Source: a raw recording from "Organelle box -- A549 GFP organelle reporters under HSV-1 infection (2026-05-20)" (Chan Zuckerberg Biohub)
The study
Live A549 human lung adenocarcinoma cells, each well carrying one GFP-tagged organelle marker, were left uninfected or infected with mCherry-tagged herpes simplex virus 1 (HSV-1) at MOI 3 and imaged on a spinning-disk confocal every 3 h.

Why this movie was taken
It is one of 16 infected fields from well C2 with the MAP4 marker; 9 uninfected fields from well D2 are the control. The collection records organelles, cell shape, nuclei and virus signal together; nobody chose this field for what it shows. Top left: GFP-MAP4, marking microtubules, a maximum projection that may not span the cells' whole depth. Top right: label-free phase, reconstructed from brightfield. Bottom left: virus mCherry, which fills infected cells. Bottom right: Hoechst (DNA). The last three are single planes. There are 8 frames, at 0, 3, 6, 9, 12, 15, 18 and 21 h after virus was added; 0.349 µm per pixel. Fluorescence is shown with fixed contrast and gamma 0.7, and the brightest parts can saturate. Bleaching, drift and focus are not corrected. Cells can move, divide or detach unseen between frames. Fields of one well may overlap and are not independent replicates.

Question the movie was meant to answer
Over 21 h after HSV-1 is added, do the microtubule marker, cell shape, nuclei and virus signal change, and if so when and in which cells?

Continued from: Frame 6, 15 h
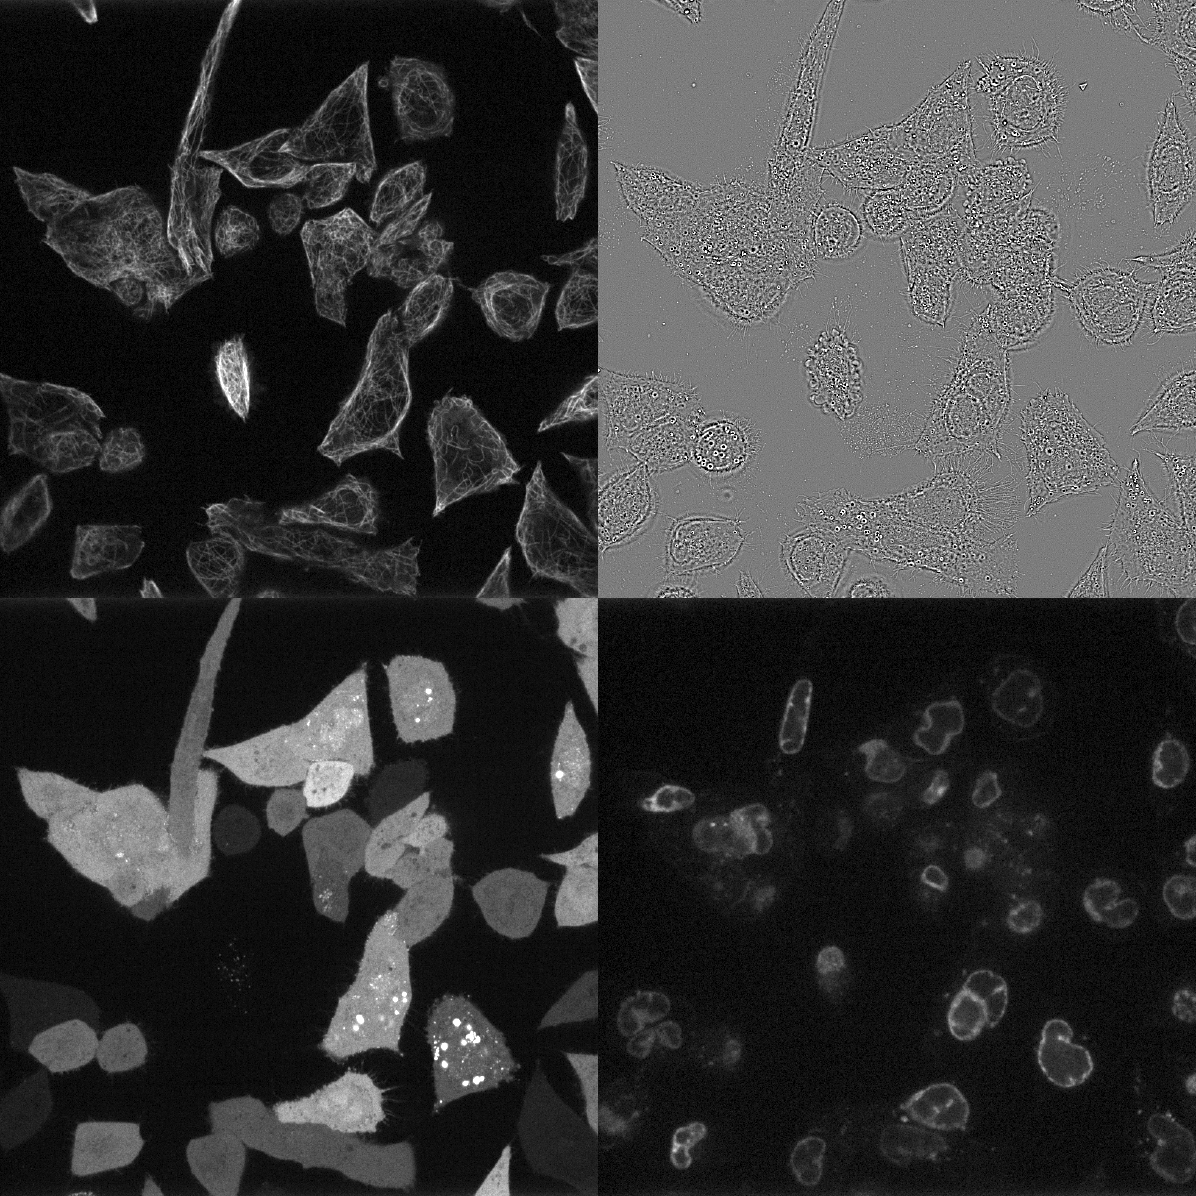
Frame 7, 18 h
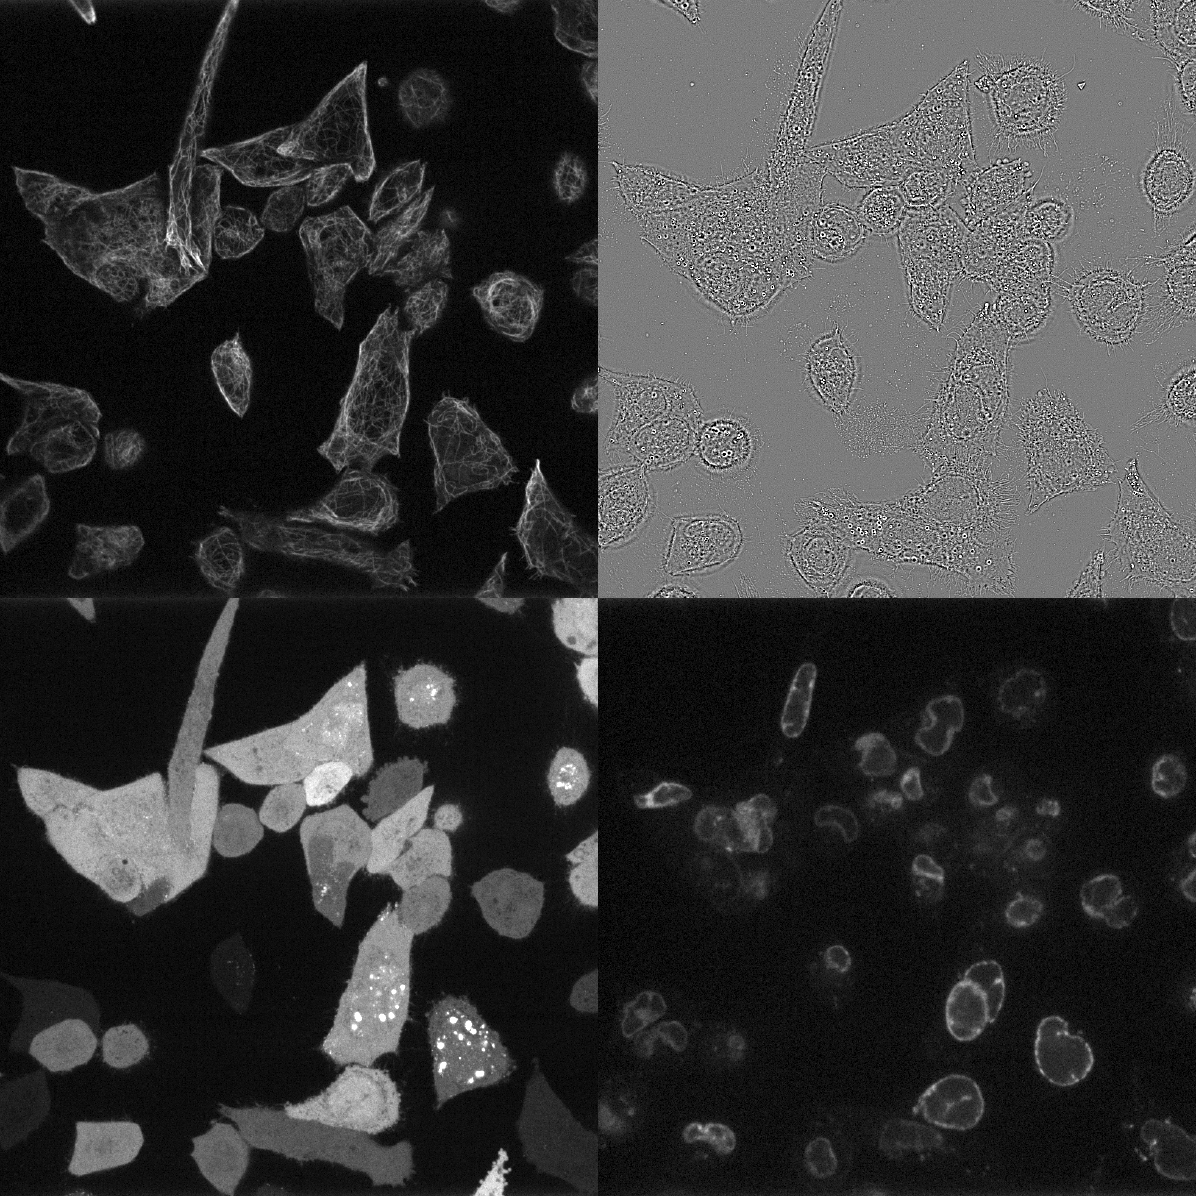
The last holdout has entered viral gene expression while cells infected earlier are rounding up. The bright spindle cell now has faint mCherry throughout its cytoplasm, and its DNA signal has become a small ring like that of its infected neighbours. Its surface is less blebbed and its MAP4 is about half as bright, with separate filaments visible. The specks of 15 h therefore came just before its own expression; delayed primary infection or spread from neighbours could explain the lag. The two late compact cells have also brightened.

Elsewhere, the right-margin spindle cell has become a small oval with its mCherry bodies clustered over the nucleus, and the D-shaped cell and a faintly positive cell on the right have rounded, leaving retraction fibres. This probably reflects adhesion loss. MAP4 filaments circle the nucleus in the rounded right-hand cell and the bright cell of the lower pair. The large isolated cell has now largely lost its edge bundles: edge MAP4 is below half its 12 h level while the centre is unchanged, so the two are about equal. Uniform bleaching would dim both. Thus microtubules are still being reorganised, and the edge-bundled state was a passing stage in this cell.

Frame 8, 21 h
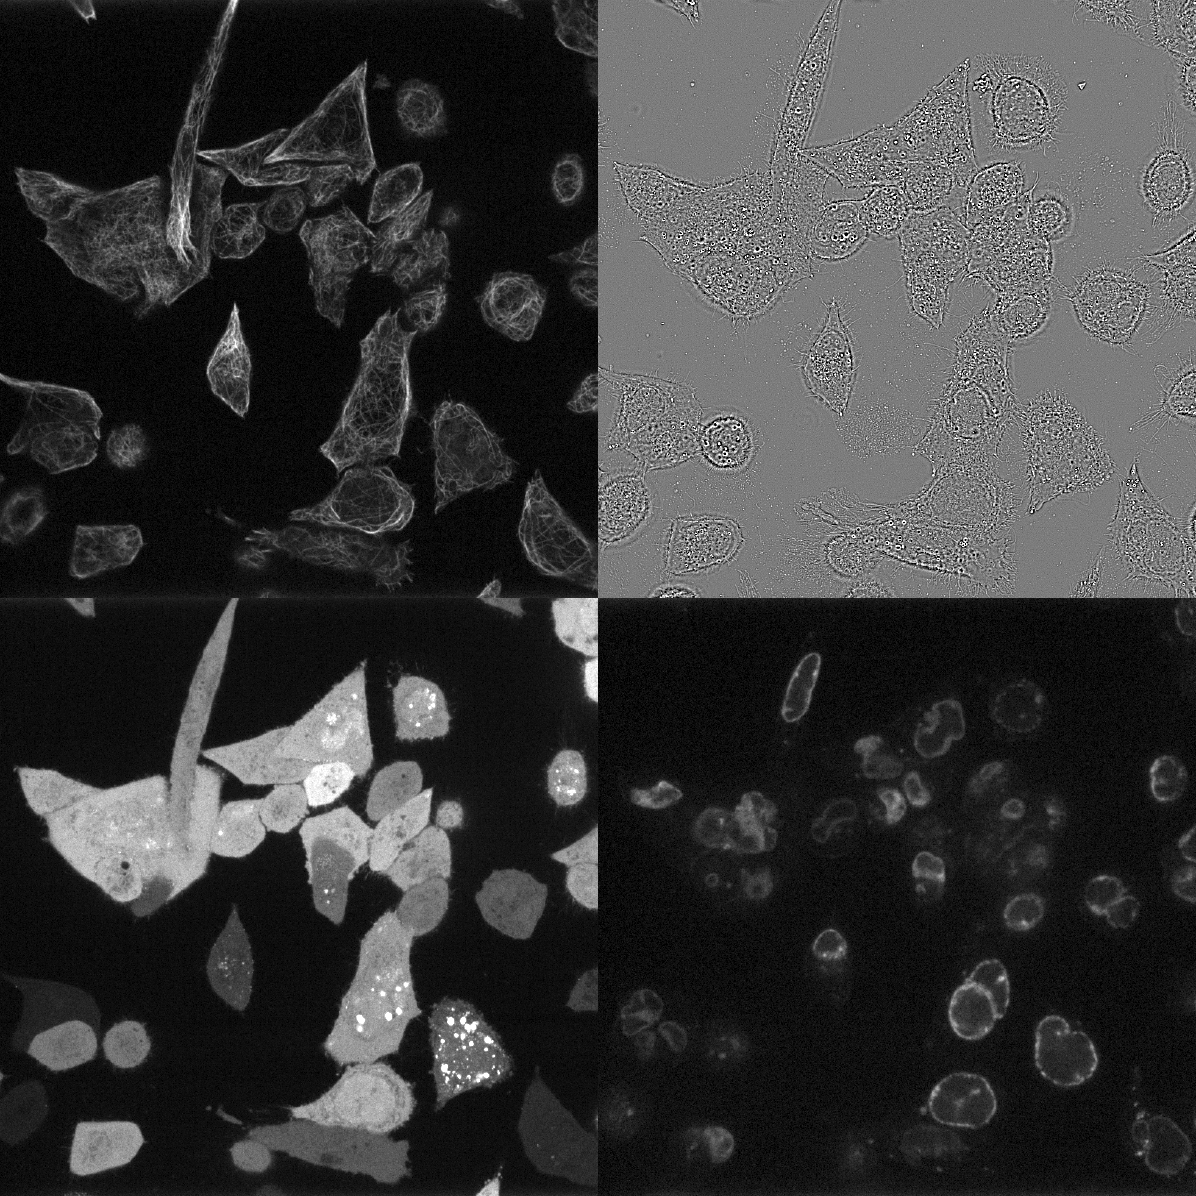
The latest-infected cells are catching up while older infections keep accumulating mCherry bodies and losing attachment. The spindle cell in the middle has clearly raised its mCherry, with more specks near its centre, confirming its own viral gene expression. It has enlarged and regained a pointed end, and its MAP4 is slightly brighter than at 18 h but only about half its 9–15 h level, so most of the dimming that came with expression remains. The compact cell beside the left-hand island has also brightened and widened, and a scalloped neighbour in the central group has smoothed into an oval, so cells can still change shape after infection.

In the upper triangular cell a bright mCherry cluster now sits in the nuclear notch. It also takes Hoechst, so it may be a nuclear lobe or a DNA-containing body rather than Golgi. The dim cell of the lower pair has drawn in one end, leaving a torn strand, and the small cell beneath it has rounded, which suggests failing adhesion. MAP4 bundles encircle the nucleus in the bright cell above. Microtubules therefore persist at 21 h, rearranged to different degrees, and edge bundles are gone from the large isolated cell. Uninfected fields at this hour are nearly confluent with filaments across their cells, which links the remodelling to infection.

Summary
In these A549 cells, microtubules carry organelles and support spread shape, while HSV-1 uses the nucleus to transcribe and copy its DNA. At 0 h the cells formed flat islands with fine interphase arrays and no detectable mCherry. By 3–6 h many had contracted and separated, leaving retraction fibres, while viral expression began in two cells and rose to about a dozen. From 6 h, DNA in several positive cells was confined to a rim around a dark interior, probably because replication compartments displaced chromatin [PMC5378911]. Expression reached nearly every cell by 12 h, when some had spread again, though cell cover stayed well below its 0 h level. mCherry puncta and bodies lay mostly inside nuclei, often at the chromatin rim. MAP4 filaments became sparser and collected at cell edges or around nuclei. In the large isolated cell edge bundling peaked at 12 h and had gone by 18–21 h. Some cells rounded from 15 h. The middle spindle cell showed cytoplasmic mCherry only at 18 h, and its MAP4 fell to about half.

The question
Largely answered. All four features change. Viral expression starts in two cells at 3 h, spreads by 6–9 h and is nearly universal at 12 h, leaving three dark cells, two of which turn on at 15 h and one at 18 h. Chromatin rims appear from 6 h, mainly in positive cells, and mean nuclear Hoechst falls to under half by 6 h. Microtubules redistribute from 6 h without complete loss, to different degrees. Cell cover falls from about 68% of the field to 47% at 6 h and recovers little; some cells round at 15–21 h. Another infected field of the well shows the same course. Four uninfected fields show none of it: cells stay spread, grow towards confluence and keep dividing, with no mCherry or chromatin rims and only a modest Hoechst decline. The contraction, rims and rounding therefore go with virus exposure, with the limit of one well each. Whole-field MAP4 falls by about 60%, but control focus is too variable to separate bleaching from loss. The isolated cell's changing edge-to-centre ratio is safer evidence. In Vero cells the viral protein ICP0 dismantles microtubule networks [PMC2882321]; here filaments persisted.

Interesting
1. Contraction precedes the reporter and partly reverses around its onset. The long upper cell shrank to a spindle by 6 h, then re-extended along its former path from 9 h. Uninfected cells did not contract, so imaging stress is unlikely, but an entry response, an innate response or something else in the inoculum could do it. Compare virus-free inoculum and UV-inactivated virus at 10-minute intervals, with and without ROCK inhibition.

2. Large mCherry bodies are nuclear and do not follow diffuse mCherry level. The large isolated cell has dim cytoplasm but many bodies, over 80% of their area within its nuclear outline, while brighter neighbours lack them. Tagged capsid protein VP26 can form such nuclear aggregates [PMC3432071], but the tag here is not stated. The location is fairly certain for that cell, the identity is not. Test with capsid staining, a replication-compartment marker and correlative electron microscopy.

3. The middle spindle cell stayed without cytoplasmic mCherry until 18 h, with a few specks at 12 h and more at 15 h. Onset differed by more than 3 h between cells in another HSV-1 study [PMC5671993], but a 15 h spread is far longer. Secondary infection or delayed primary infection could explain it; I am unsure. Add neutralising antibody or acyclovir after entry, and track incoming capsids.

